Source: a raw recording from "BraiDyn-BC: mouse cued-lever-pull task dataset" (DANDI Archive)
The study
Water-restricted, head-fixed mice (25 in all) learned over 15 sessions to pull a lever with the right forelimb within 1 s of a tone and hold it for water, during wide-field calcium imaging of dorsal cortex.

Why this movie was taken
One of many recordings collected to relate cortex-wide activity to movement and learning; this excerpt was not chosen for its content. Awake female VG1-GC#52 (VGluT1-Cre::Ai162, 127 days), training day 13. GCaMP6s in excitatory neurons reports population calcium, not single cells, through intact skull. Left panel: blue-excited fluorescence, fixed contrast. Right: blue minus violet dF/F, brighter = more active, -4.5% to +21.1%, against each pixel's 25th percentile in this clip; some blood-flow signal remains on vessels. Olfactory bulbs top, visual cortex bottom, left hemisphere left; may be rotated or mirrored. 199 frames, 0-59.4 s, 0.3 s apart, each averaging 9 raw frames, so faster changes blur. No scale. Tones (0.2 s): 3.9 (pull too short), 9.3, 35.8, 48.0 (successful), 22.2 s (missed). Water: 9.7, 36.1, 48.3 s. Longest pulls: 9.5-14.8, 48.2-50.5, 36.0-37.3 s; briefer pulls also occur without a tone. Main licking: 9.6-15.6, 36.1-37.3, 48.3-52.0 s.

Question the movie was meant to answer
Does cortical activity change around tones, pulls, licks and water, or at other times, and if so where and when?

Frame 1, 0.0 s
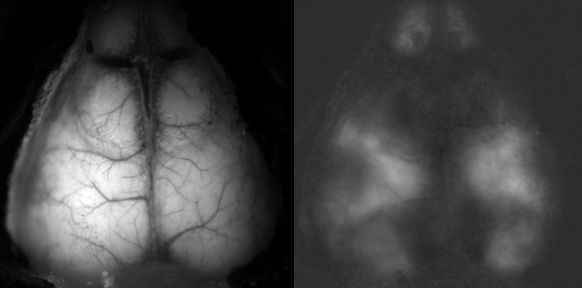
The dorsal cortex works here as two mirror-image sheets of connected areas: frontal motor areas behind the olfactory bulbs, somatosensory body maps further back and to the side, retrosplenial cortex along the midline, and visual cortex at the rear. Excitatory neurons exchange signals within and between these areas and across the callosum. When they fire, calcium enters and GCaMP6s brightens, decaying over roughly a second, so each frame reports the recent summed activity of somata, dendrites and axons. After 13 days of training, the tone should engage auditory and motor circuits, the pull forelimb sensorimotor cortex, and water and licking orofacial areas; the recording tests whether such changes appear, or arise at other times.

The cortex is already active almost 4 s before the first tone. Both hemispheres show raised calcium in parietal territory that probably includes limb and trunk somatosensory cortex. On the left, this activity curves around a quieter lateral patch, possibly the barrel field. Posterolateral, probably visual, cortex and the olfactory bulbs are moderately raised, while frontal and midline retrosplenial cortex sit near their clip baseline. This regional pattern argues against uniform arousal. No pull or lick is recorded here and the load sensor averages only 0.3 of its session mean, so the limb signal may be left over from a movement just before the clip, or spontaneous.

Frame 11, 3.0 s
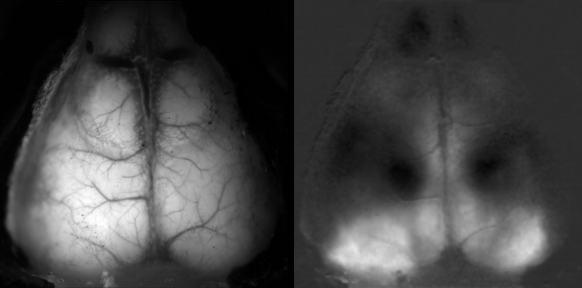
The cortex hands its activity from somatosensory to visual and then retrosplenial networks within 3 s, before any tone and while the mouse sits nearly still (load sensor 0.1-0.3 of its session mean). The parietal populations lose their raised calcium over about 1 s, at a rate compatible with firing having slowed and GCaMP6s decaying, and by 2.1 s they lie below their clip baseline. Reduced drive or inhibition could explain this, though leftover blood-flow signal may deepen the dip. Around 1.5 s, paired medial frontal (probably secondary motor) spots and the left lateral patch brighten weakly. The patch therefore acts separately from the somatosensory territory around it, in keeping with a barrel-field identity.

Visual cortex, dim on the right at 2.1 s, then activates strongly on both sides by 2.7 s, about 9% above baseline. Retrosplenial cortex, only weakly raised since 1.8 s, follows one frame later, reaching about 10% at 3.0 s. That speed and order favour neural firing over slow blood flow. These areas are reciprocally connected, so visual firing could recruit its midline partner; spontaneous activity, arousal, eye movement or an unrecorded visual input could start it. The tone cannot be the cause, since it comes 0.9 s later.

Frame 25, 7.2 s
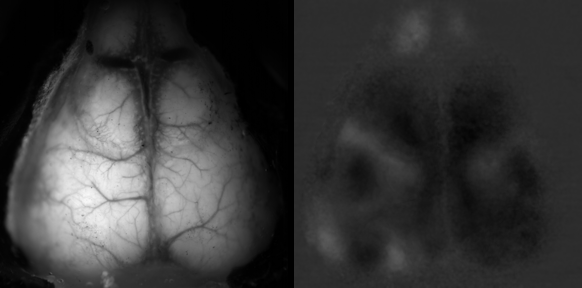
The cortex passes its visual burst forward to retrosplenial and frontal areas, then enters broad sensorimotor activation around the tone before quieting. Retrosplenial calcium peaks at 3.3 s, about 15% above baseline, when visual cortex has already halved. By 3.6 s lateral frontal, probably motor, areas rise sharply on both sides. This precedes the 3.9 s tone, so it may reflect spontaneous back-to-front activity or movement preparation.

The mouse then makes its too-short pull and licks (both 4.1-4.4 s), and limb cortex reverses at once, from about -3% at 3.9 s to +4% at 4.2 s and +8% by 4.8 s on both sides. Limb and mouth movement with sensory feedback probably drive this, since no water came. The left side later curves more strongly around the quieter presumed barrel field, fitting a right-forelimb pull, but bilateral activation suggests wider movement. Right visual cortex is also strongly active from 4.5 to 5.4 s. The tone's own contribution cannot be separated.

Between 5.7 and 6.6 s frontal and medial populations fall below baseline. A left anterolateral focus, possibly mouth cortex, is the strongest area at 5.7 s and outlasts the limb signal. Olfactory bulb activity, raised from about 5.1 s, also outlasts this drop, perhaps reflecting sniffing.

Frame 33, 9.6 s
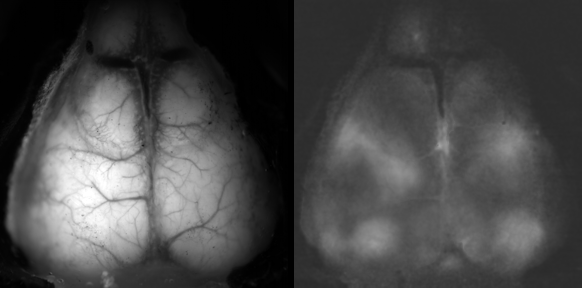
Visual cortex activates before the tone, then activity broadens across the cortex as the pull begins. On the left at 7.2 s, two weak foci, possibly higher visual areas, flank a quiet gap. By 8.1 s visual and retrosplenial populations brighten on both sides. Retrosplenial activity dips by 8.7 s, and visual activity condenses into paired foci, probably primary visual cortex, with the left one filling the gap. These are strong by 9.3 s, so they began without the tone. Spontaneous activity, arousal or eye movement could drive them.

Between 9.3 and 9.6 s, calcium rises through frontal and somatosensory cortex, most clearly in bilateral presumed limb territory, while the visual foci weaken. The timing fits the tone, the 9.5 s pull and the start of licking. Movement commands and limb feedback probably dominate, because water at 9.7 s comes too late to start this rise. Sharp midline and vessel outlines suggest brain movement or blood-flow residue, so part of the diffuse rise may not be neuronal.

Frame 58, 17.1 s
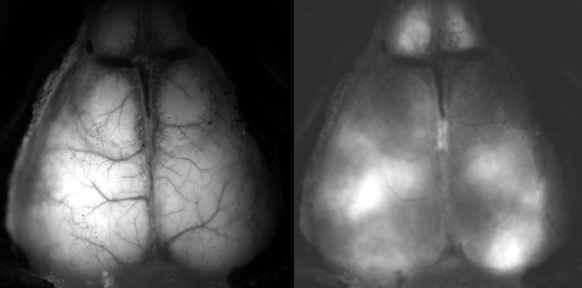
The cortex first engages presumed mouth areas, then holds a limb-centred state while the mouse pulls and licks, and finally adds left posterior parietal and right visual cortex. At 10.2 s, early in the 9.5-14.8 s pull and its licking, a left anterolateral focus is the most active area, about 17% above baseline, fitting mouth cortex driven by licking. It halves by 11.4 s, and limb bands then dominate, the right more than the left although the right forelimb pulls, so the other limb or general posture probably contributes. The bands persist to 14.7 s, though weaker after 12.0 s; outlasting GCaMP6s decay, they imply continued firing. Meanwhile left visual cortex and medial frontal areas sink to or just below baseline. Inhibition or lost drive could explain this, though residual blood-flow signal may deepen the dips.

The lever is let go at 14.8 s but pulled again at 15.1-15.6 s with licking, and limb activity rises with this second pull, most on the right. From about 16.5 s, after licking pauses, activity spreads over the quiet left lateral patch and peaks just posteromedial to it, at about 20%, as right visual cortex lights up. This starts before a brief pull and licks at 17.1-17.4 s, while body movement is high, so whisking, posture or arousal could drive it. The olfactory bulbs rise steadily from 14.1 s, compatible with sniffing.

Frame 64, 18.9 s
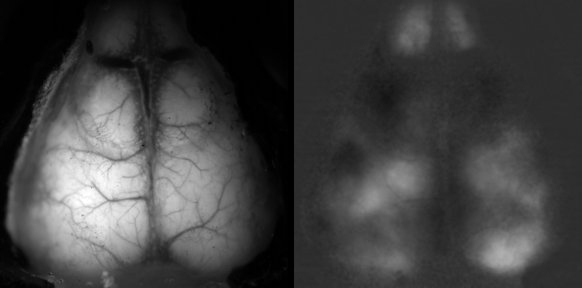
The cortex winds down from its burst, but not everywhere at once, after the brief pull and licks of 17.1-17.4 s end. The intense left parietal focus and right visual cortex stay near 20% above baseline until about 17.7 s. The left focus then fades over roughly 1 s, as expected if firing falls and GCaMP6s decays. Right visual cortex fades less and is the strongest cortical area left at 18.9 s, so its neurons probably keep firing. Its left counterpart is about half as active, which could reflect one-sided visual input or uneven spontaneous activity.

Lateral frontal, probably motor, populations sink below baseline from 18.0 s, and midline retrosplenial cortex falls back to baseline by 18.9 s. With the pull and licking over and no tone, reduced movement drive is plausible; the load sensor falls from 1.7 to 0.7 of its session mean. Midline and vessel outlines also fade, so ending brain motion or blood-flow change may contribute to the diffuse drop.

A separate site drops below baseline by 18.6 s, in front of and lateral to the earlier quiet patch, while that patch itself is still fading from the burst. Neighbouring parts of lateral somatosensory cortex therefore switch independently, perhaps whisker against face territory. Olfactory bulb activity persists.

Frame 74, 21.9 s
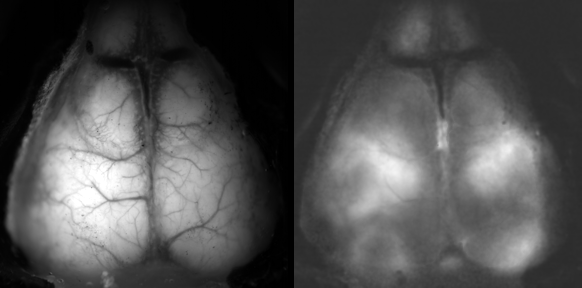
The cortex finishes winding down, then re-enters a broad sensorimotor state before the 22.2 s tone, as the mouse starts licking unprompted. Parietal calcium fades to 19.8 s, and olfactory bulb activity falls near baseline, so any sniffing drive probably eased. Right visual cortex remains the strongest area to 20.4 s, when paired retrosplenial areas briefly brighten.

By 21.0 s presumed limb somatosensory cortex begins to rise on both sides while lateral frontal areas dip. Between 21.3 and 21.9 s limb calcium doubles to about 17%, frontal and anterolateral, possibly mouth, areas recover and the bulbs reactivate. Licks are recorded from 21.5 s and the load sensor rises, so self-initiated licking and body movement with sensory feedback are the likely cause of the fast phase; the slow start before the first lick could be preparation or unrecorded movement. The bright midline sinus and sharp vessel outlines suggest added brain motion or blood-flow signal, so the diffuse part is less certain.

Left lateral cortex, including the quiet patch and the site that dipped at 18.9 s, is now active, with only a shallow relative gap. The patch is thus not always silent, as a barrel field engaged by whisking or face movement would be.

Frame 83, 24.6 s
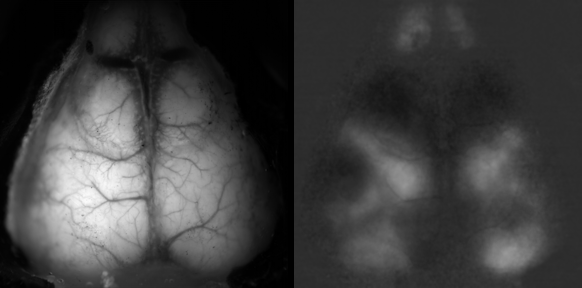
The cortex was already in a broad sensorimotor state, with the mouse licking, when the 22.2 s tone arrived, and it shows no distinct extra response before narrowing to limb and visual areas. Limb, frontal and anterolateral, possibly mouth, cortex only continue their earlier climb to 22.5-22.8 s, when licking has just stopped (22.4 s). Ongoing licking and movement may have competed with the cue: the only pull recorded is a brief one at 23.5 s, too late to be rewarded. A single miss cannot show that this caused the failure. The midline signal fades by 22.8 s while limb cortex stays near 18%, which favours neural firing there.

Left visual cortex fills from a ring into a broad patch by 22.8 s, making visual activation bilateral by 23.1 s, though the right remains stronger. Limb calcium is already falling at the late pull, so so brief a movement adds no visible peak. From 23.4 s frontal populations fall, reaching below baseline by 24.6 s, consistent with lost motor drive or inhibition. Limb areas fade more slowly, perhaps kept active by posture and feedback.

The gap behind the active left lateral band deepens into a distinct quiet patch, in keeping with a separate, possibly barrel, field. Olfactory bulb activity persists.

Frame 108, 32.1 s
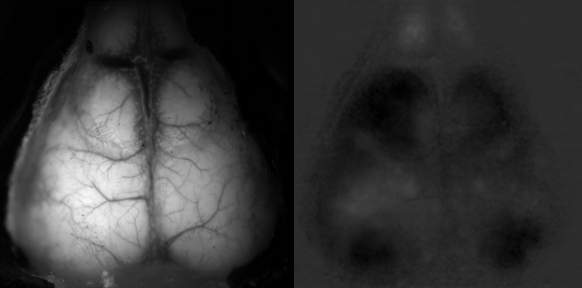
The cortex drops its limb-visual state, fires a visual burst that passes forward, and later enters a frontal-midline state that ends in an untoned pull. By 25.8 s limb calcium has collapsed, visual cortex lies below baseline and bulb activity is gone, consistent with reduced body feedback and sniffing. A weak midline rise at 26.1 s is followed by a low at 27.0 s. Within 0.3 s, at 27.3 s, visual cortex then ignites, about twice as strongly on the left (19%) as on the right (10%), with lateral frontal and retrosplenial areas joining and limb cortex staying suppressed. The burst is over by 27.9 s, midline areas outlast it, and limb cortex, mostly right, rises briefly around a short pull at 28.2 s.

Almost the whole cortex is below baseline at 29.1 s. By 29.7-30.3 s frontal and retrosplenial populations form a continuous medial band while somatosensory and visual areas stay low. Frontal cortex then surges to about 15% at 30.6 s, in the frame holding a brief pull and licks (30.7-30.8 s), and limb cortex follows to 31.2 s. Motor command followed by limb feedback fits this order, though sharp vessel outlines make the diffuse part uncertain. By 32.1 s frontal and visual areas are below baseline, left parietal cortex stays weakly active, and the bulbs are slightly raised.

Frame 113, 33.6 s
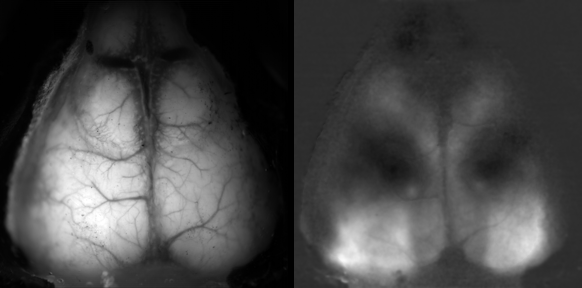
The cortex sinks into a low state, then visual cortex ignites on both sides, followed within 0.3 s by the midline network. To 33.0 s frontal and lateral somatosensory populations fall below baseline and bulb activity drops away, compatible with less movement and sniffing drive. Two small, symmetric parietal foci stay relatively active; they may be trunk or hindlimb cortex, though their identity is uncertain.

A weak right posterolateral focus appears by 32.7 s, but left visual cortex stays suppressed until both sides brighten abruptly by 33.3 s. The straight medial edge of this activation suggests a real areal border, favouring synchronous firing over slow blood flow. Lateral frontal areas rise with it, and retrosplenial and medial frontal cortex join by 33.6 s, while presumed limb cortex stays low. This resembles the 3.0 s visual-retrosplenial event and precedes the next tone by 2.2 s. Spontaneous rebound from the low state, an eye movement or unrecorded visual input could drive it.

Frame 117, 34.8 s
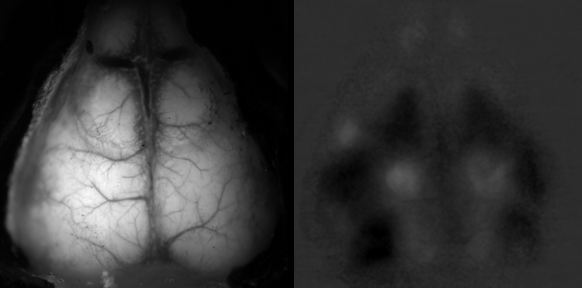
The visual-midline event proves brief, and activity passes forward before settling in limb cortex, still without a tone. Visual calcium collapses by 33.9 s as bilateral frontal, probably motor, populations brighten further. The visual core then drops below baseline by 34.2 s, more deeply on the left, while its medial border and retrosplenial cortex stay active. Recurrent inhibition after the burst could silence the core first. The fall looks faster than GCaMP6s decay readily explains, so blood-flow residue or the subtraction may exaggerate it.

Presumed limb cortex, the quietest region at 33.6 s, reverses: a left focus emerges there by 34.5 s. By 34.8 s it stands out with a weaker, ring-like right partner and a left anterolateral focus, possibly mouth cortex, while frontal and lateral somatosensory areas sink below baseline. The bulbs recover slightly. A small movement, posture or spontaneous rebound could drive this; with the tone 1.0 s away, preparation to pull remains only a guess.

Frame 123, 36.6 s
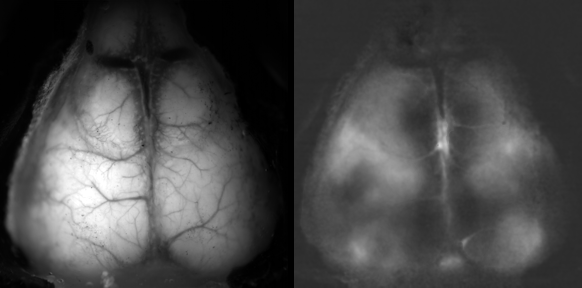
The cortex falls into a deep low state just before the tone, then switches within about 0.5 s to visual and then sensorimotor activation as the mouse pulls and licks. Between 35.1 and 35.7 s frontal, lateral somatosensory and visual populations sink below baseline, apart from a brief right visual focus. The limb foci fade too, leaving a weak left band, which weakens the guess of preparation to pull.

Visual cortex reverses on both sides at 36.0 s, just after the 35.8 s tone, while limb cortex is still weak. A sound-evoked or arousal response is plausible, though similar activations arose without tones. By 36.3 s limb cortex and the anterolateral, possibly mouth, foci brighten, strengthening to 36.6 s. The stronger left side fits a right-forelimb pull, but pull, water and licking overlap too closely to separate.

Medial frontal and parietal-midline tissue rises little, and the left lateral quiet patch reappears, so engagement is selective. Bright midline and vessel outlines suggest added motion or blood-flow signal.

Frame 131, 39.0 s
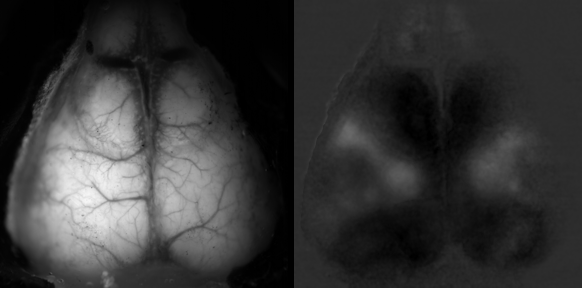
The cortex narrows from broad task activation to limb somatosensory cortex, which peaks only after the pull and main licking end at 37.3 s. The midline and vessel signals are nearly gone by 37.5 s while presumed limb cortex keeps brightening, so its rise is more likely neuronal than residual motion or blood flow. The right side is bright by 37.5 s; the left strengthens to about 15% at 37.8-38.1 s, mostly at its posteromedial end, possibly hindlimb or trunk cortex. No further pull or lick is recorded, so letting go and readjusting the body could drive this late rise through sensory feedback, though GCaMP6s lag contributes and the load sensor cannot say which limb moved.

Frontal activity is already weakening by 37.5 s and falls below baseline by 38.7 s, fitting reduced motor drive or inhibition. Visual cortex follows, deeply suppressed by 39.0 s; residual blood-flow signal may exaggerate these dips. The bulbs rise at 37.5-38.1 s, perhaps with sniffing, then fade. The left quiet patch stays distinct inside the active band, supporting a separate field.

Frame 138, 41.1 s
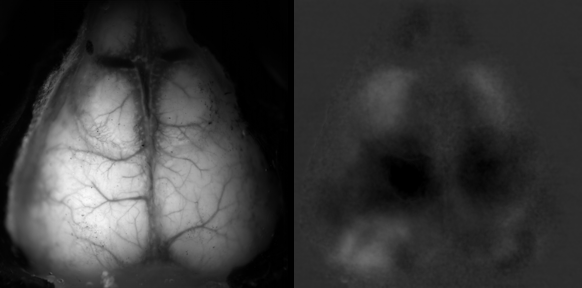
The cortex passes activity from limb areas to the retrosplenial network, drops into a low state, then ignites visual and lateral frontal cortex, with no tone, water, pull or licking and almost no body movement (load sensor 0.2 of its session mean after 40 s). By 39.3 s limb calcium fades as paired retrosplenial bands brighten. Their straight borders, and the vessels crossing them as dark lines, favour a tissue signal from neurons. Limb activity holds on weakly at 39.6 s, but by 40.2 s most of the cortex is below baseline; blood-flow residue may exaggerate so fast a drop.

Right visual cortex is already active then, while the left is suppressed; the left joins by 40.5 s and dominates by 40.8 s. A lag of about 0.3 s exceeds callosal conduction, so slow recruitment or separate drives seem likelier. Lateral frontal, probably motor, areas join at 40.8 s and outlast the fading visual burst, while limb cortex stays suppressed. The right side also led at 32.7-33.3 s, but the 27.3 s burst was stronger on the left, so either hemisphere can lead. Spontaneous activity is likely, though eye movement remains possible. Retrosplenial cortex barely joins this time, so its coupling to visual cortex is not fixed.

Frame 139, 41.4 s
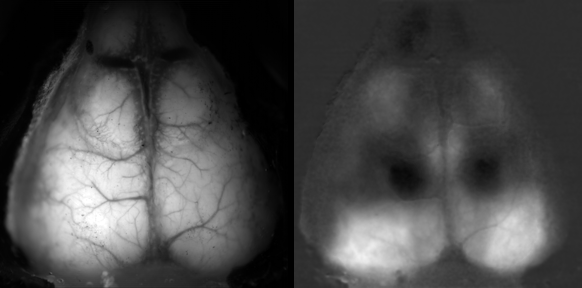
Visual cortex re-ignites on both sides within 0.3 s, far more strongly than in the burst that was fading at 41.1 s, and recruits the midline network. Its populations go from patchy, left-dominated activity to a near-symmetric activation about 15% above baseline, so many excitatory neurons probably fired almost together. The strongest part is lateral, probably primary visual cortex. A weaker medial band, probably retrosplenial and medial higher visual cortex, meets it at a straight border, and paired bands also rise further forward along the midline. Vessels cross the active tissue as dark lines, which favours neuronal calcium over blood flow.

Presumed limb cortex does not join: its suppressed surround recovers, leaving two compact quiet cores, deeper on the left. Lateral frontal areas hold steady. The load sensor is near its minimum, so little body-feedback drive, or inhibition, could explain this.

With no tone, water, pull or licking, spontaneous synchrony, arousal or an eye movement is plausible. Retrosplenial cortex, which barely took part at 40.8 s, now joins clearly, so it may need a stronger or more bilateral visual burst.

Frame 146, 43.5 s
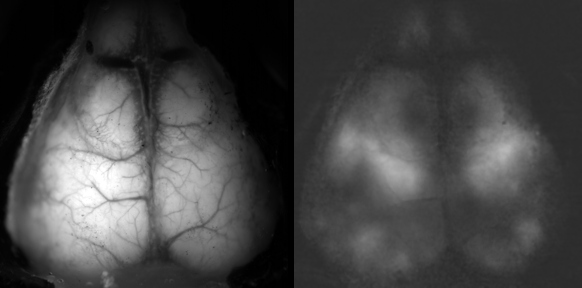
The cortex passes activity from visual areas to the midline and frontal network, then swings to limb somatosensory cortex as the mouse makes an untoned pull, repeating the 33.3-34.5 s order. Primary visual cortex stays strongly active to 41.7 s and drops by 42.0 s, while its medial border, retrosplenial cortex and frontal areas stay active or brighten, as reciprocal connections could allow. By 42.6 s frontal activity has faded to a narrow midline band, and compact lateral visual foci stand out again, strongest on the left, probably local persistence or re-firing.

The mouse pulls at 42.7-43.1 s and licks at 42.8-43.1 s. The two suppressed limb cores fill in by 42.9 s, and by 43.5 s the same tissue is the most active, about 11% above baseline, with a band reaching anterolaterally on each side, as retrosplenial cortex quiets. Movement and sensory feedback therefore probably drive this rise, although the same order appeared at 34.5 s without a pull. The visual-midline burst came 1.3 s before this pull, so it may belong to the run-up, or merely fall nearby. The left quiet patch lies just behind its band. The bulbs recover too, compatible with sniffing. Midline and vessel outlines stay weak, favouring neuronal calcium.

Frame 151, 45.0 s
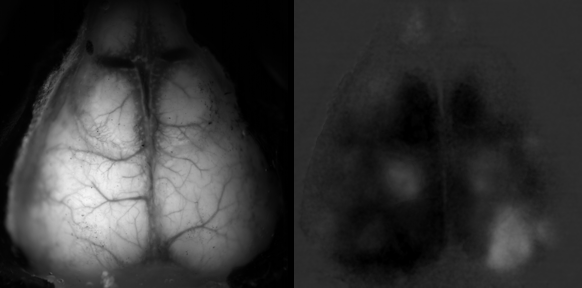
The cortex winds down from its limb-centred state into another low state, from which right visual cortex alone ignites. The limb bands shrink from their anterolateral ends by 44.1 s, about 1 s after the brief pull and licks, leaving compact posteromedial foci, strongest on the left, that fade last. These probably include hindlimb or trunk cortex, so forelimb and mouth drive may have ended before posture-related feedback, though local persistent firing could also explain it. The bulbs peak at 43.8-44.4 s and then fade, later than the limb peak, as sniffing after the movement would do.

Frontal populations sink from 44.1 s, and by 45.0 s medial frontal cortex, probably secondary motor, is deeply below baseline on both sides. Lost drive or inhibition is likely, but the emerging midline outline suggests blood-flow residue or motion exaggerates the dip.

Right visual cortex, itself suppressed at 44.4 s, begins recovering at 44.7 s and is active by 45.0 s, about 5% above baseline, while the left stays suppressed. The two visual cortices can therefore act separately. The right also acted first at 32.7 and 40.2 s, but the left was stronger at 27.3 s, so a fixed right bias is uncertain. Spontaneous rebound or one-sided visual input could explain this burst.

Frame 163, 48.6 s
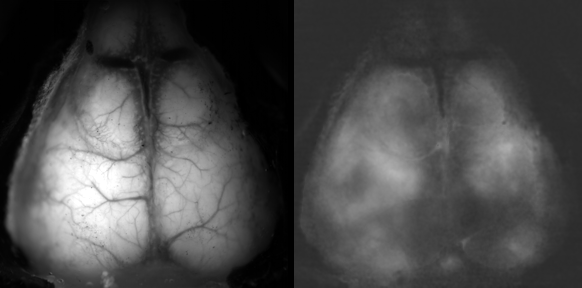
The cortex swings from a one-sided visual burst through a quiet-like midline state into broad task activation. Right visual activity collapses by 45.6 s as frontal areas recover and a small left visual focus appears; by 46.2 s both visual cortices are deeply below baseline, and the left never visibly matches the right. By 46.8 s paired retrosplenial and medial frontal bands brighten while somatosensory cortex sinks and the bulbs are low, repeating the opposition seen at 29.7 s. The load sensor is then at its lowest (0.1 of its session mean), fitting reduced body-feedback and sniffing drive.

As that band fades, activity grows just behind the left quiet patch, already clear at 47.7 s and stronger at 48.0 s, when the bulbs recover. It starts before the 48.0 s tone, so the cue cannot have begun it; early movement, whisking or spontaneous activity could. Limb cortex climbs from 48.3 s, with the 48.2 s pull. By 48.6 s, after pull, water and lick onset, bilateral presumed limb and frontal cortex activate strongly, while retrosplenial cortex stays comparatively quiet. Movement commands and feedback probably dominate, though bright vessel outlines suggest added motion or blood-flow signal.

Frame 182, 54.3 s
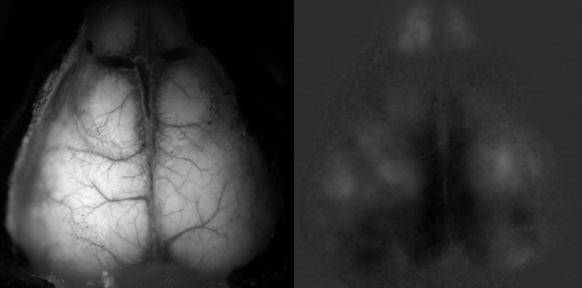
The cortex sustains a limb-centred state through the pull and licking, adds visual and left posterior parietal cortex soon after licking stops, then drops into a low state. The left limb band is brightest at about 49.2-49.8 s, during the pull, fitting right-forelimb drive and feedback. After the 50.5 s release both limb areas keep about two thirds of their activity while licking continues, and both rise again with a brief second pull at 51.6 s, when the right becomes the stronger. They outlast the midline vessel signal, which favours continued firing. Medial frontal and retrosplenial cortex stay comparatively quiet, while the bulbs activate by 50.1 s, perhaps with sniffing.

From 52.5 s, half a second after licking ends, both visual cortices and a left focus just behind the quiet patch brighten, peaking at 53.1 s. The focus lies in the same place as at 17.1 s, and body movement is again above average, with no pull or lick this time. A recurring movement such as whisking or a posture change, or arousal after drinking, could drive it. By 54.3 s activity has collapsed, deepest in midline and visual cortex, leaving weak limb foci and fading bulbs. Lost drive or inhibition is plausible, though blood-flow residue may deepen the dip.

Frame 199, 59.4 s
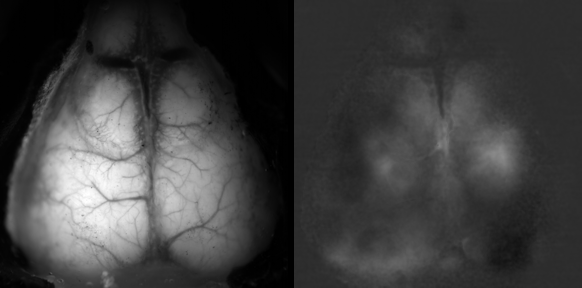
The cortex fires another visual burst and runs through its familiar states again with no tone or water, so cues and reward are not needed to drive them. At 54.6 s, one frame after the low, visual cortex ignites on both sides (about 12% left, 14% right), with retrosplenial cortex joining weakly; the mouse is almost still. By 55.2 s the burst has given way to paired medial frontal and retrosplenial bands, while presumed limb and visual cores sink, repeating the visual-to-midline order of 33.3 and 41.4 s.

After a low at 56.1 s, limb cortex rises from 56.4 s, with an untoned pull and licks at 56.3-56.6 s, and right visual cortex activates too. The limb bands peak at 57.3-57.6 s around the left quiet patch as the bulbs rise, fitting movement feedback and perhaps sniffing.

By 58.5 s limb calcium has collapsed and both visual cortices are moderately active. At 59.4 s limb activity returns, strongest on the right, in the frame where another brief pull is recorded, while right visual cortex falls below baseline. The bulbs are low, so limb activation and presumed sniffing can separate. Bright midline vessels suggest that motion or blood flow contributes to the medial rise, but less plausibly to the compact limb foci.

